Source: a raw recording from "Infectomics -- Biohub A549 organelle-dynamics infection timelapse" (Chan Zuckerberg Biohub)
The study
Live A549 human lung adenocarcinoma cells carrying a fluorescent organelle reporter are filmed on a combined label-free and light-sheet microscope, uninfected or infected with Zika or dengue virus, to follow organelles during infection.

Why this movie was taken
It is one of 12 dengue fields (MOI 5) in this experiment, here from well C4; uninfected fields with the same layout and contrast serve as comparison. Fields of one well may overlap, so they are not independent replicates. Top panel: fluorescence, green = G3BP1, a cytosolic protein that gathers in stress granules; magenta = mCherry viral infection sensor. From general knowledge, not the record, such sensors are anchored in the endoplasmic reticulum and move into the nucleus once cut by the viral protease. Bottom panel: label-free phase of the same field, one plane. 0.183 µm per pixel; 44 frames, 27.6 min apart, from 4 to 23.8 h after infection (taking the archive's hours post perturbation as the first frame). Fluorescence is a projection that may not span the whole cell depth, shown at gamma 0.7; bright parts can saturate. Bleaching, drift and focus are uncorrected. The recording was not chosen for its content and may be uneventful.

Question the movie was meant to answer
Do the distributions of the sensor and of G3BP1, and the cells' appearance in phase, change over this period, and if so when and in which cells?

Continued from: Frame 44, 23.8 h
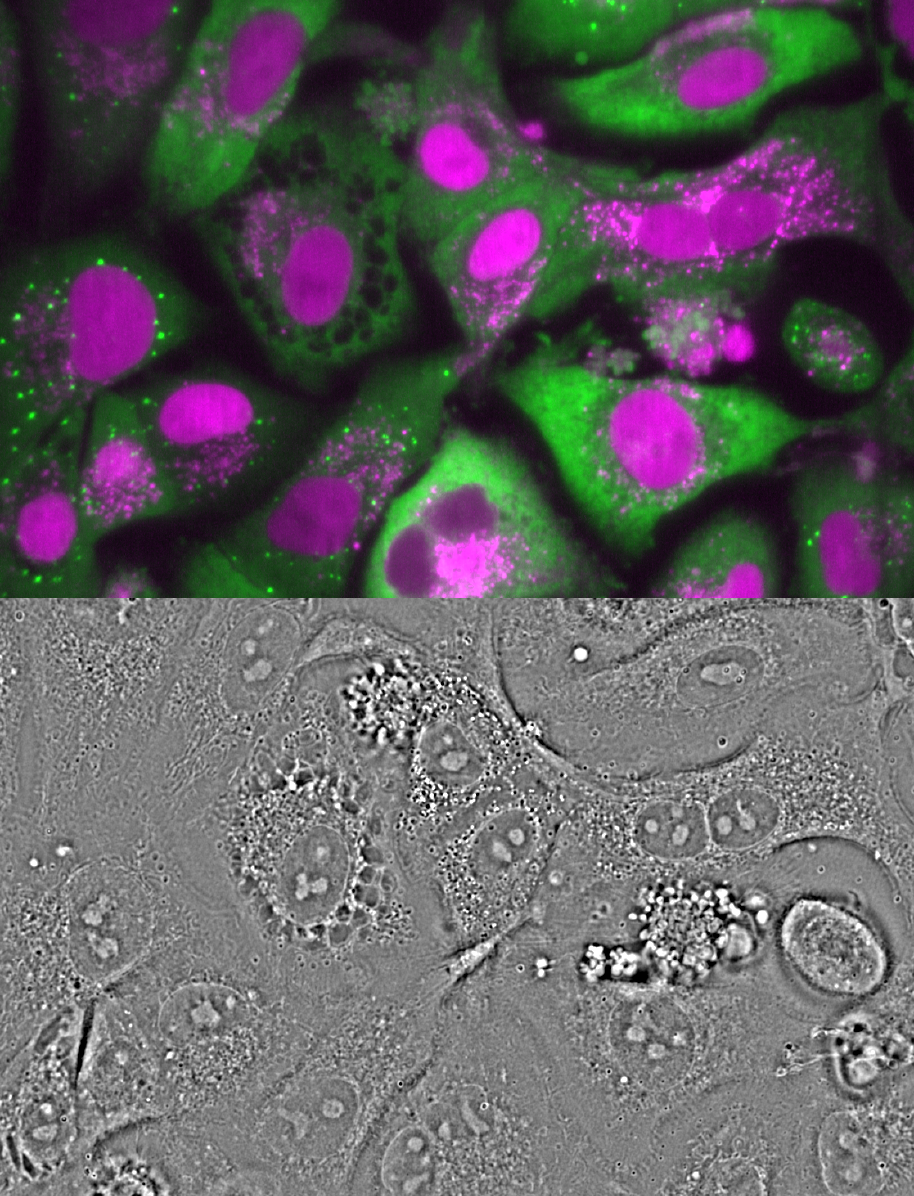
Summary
Dengue makes its proteins as a polyprotein cut partly by its own protease. The sensor reports that cutting by sending mCherry into the nucleus, while G3BP1 condenses into stress granules when translation stalls. Until about 6.5 h the A549 cells mainly crawled and reshaped, with diffuse G3BP1 and dim nuclei. Neighbours then diverged. The oval-nucleus cell's nuclear sensor began rising at about 7 h, doubled by about 8 h and neared saturation by about 14 h; other nuclei followed, several only after 13 h. Granules appeared first in the large top cell (9.1 to 10.4 h), then in the upper-left cell (from 10.9 h), the left-hand cell (from 14.6 h) and others, lasting from about an hour to many hours. Three closely followed granule-forming cells died with contraction and blebbing, at about 11.8, 19.7 and 23.3 h; a fourth, at the top edge, contracted at 17.8 h and left view. Division continued in several cells, including at 8.1 to 8.6 h and 15.5 to 16.4 h. At 23.8 h cells remained at different stages, and the lower binucleate cell still had the darkest nuclei.

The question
The movie answers partly. All three readouts change, asynchronously: nuclear sensor from about 7 h, G3BP1 from about 9 h, and death in phase from about 11.8 h. Nuclear sensor rises in most followed cells, most clearly in the oval-nucleus cell (compare 4.0, 9.5, 14.1 and 20.1 h). G3BP1 forms foci in the top cell (9.5 h), upper-left cell (14.1 h), left-hand cell (20.1 h) and elongated lower cell (23.8 h). Phase shows blebbed dying cells at 20.1 and 23.8 h, and vacuoles at 23.8 h. Sensor and granules appear in either order. Two uninfected fields from another well showed no comparable field-wide nuclear rise or granule response over the same hours, while another dengue field from this well showed both. Infection is therefore the likely cause of both. What stays open is cause cell by cell: infection is not independently marked, and thickness, focus and reporter level affect nuclear brightness. This one field also cannot link granules to death.

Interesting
1. The oval-nucleus cell formed granules twice (16.4 and 20.6 h), while the left-hand cell kept its granules for hours. This could reflect feedback between PKR and GADD34-PP1. In other work, dengue-infected Huh7 cells showed only sporadic, oscillating granules (PMC5225315), and eIF2α phosphorylation in dengue-infected A549 cells depended on PKR (PMC10653888). I am confident of the two rounds but not of the mechanism. Faster imaging with PKR knockout or GADD34 inhibition, plus puromycin labelling of translation, would test it.

2. The large cell left of centre, after clearing its granules by 19.7 h, filled with vacuoles that exclude G3BP1 (first small holes at 22.4 h, a broad belt from 22.9 h). They could be swollen ER, as in paraptosis-like death, or endosomes. The vacuoles are clear but their origin is not. ER and endosome markers, longer imaging and counts in uninfected controls would separate these.

3. Two lower daughters rejoined by 18.3 h into an apparently binucleate cell with sensor-poor nuclei. Failed cytokinesis is likely, but overlap or fusion is possible, and a viral role is speculative because another binucleate cell existed at 4.0 h. A membrane marker and counts of failed divisions in infected and control wells would test it.

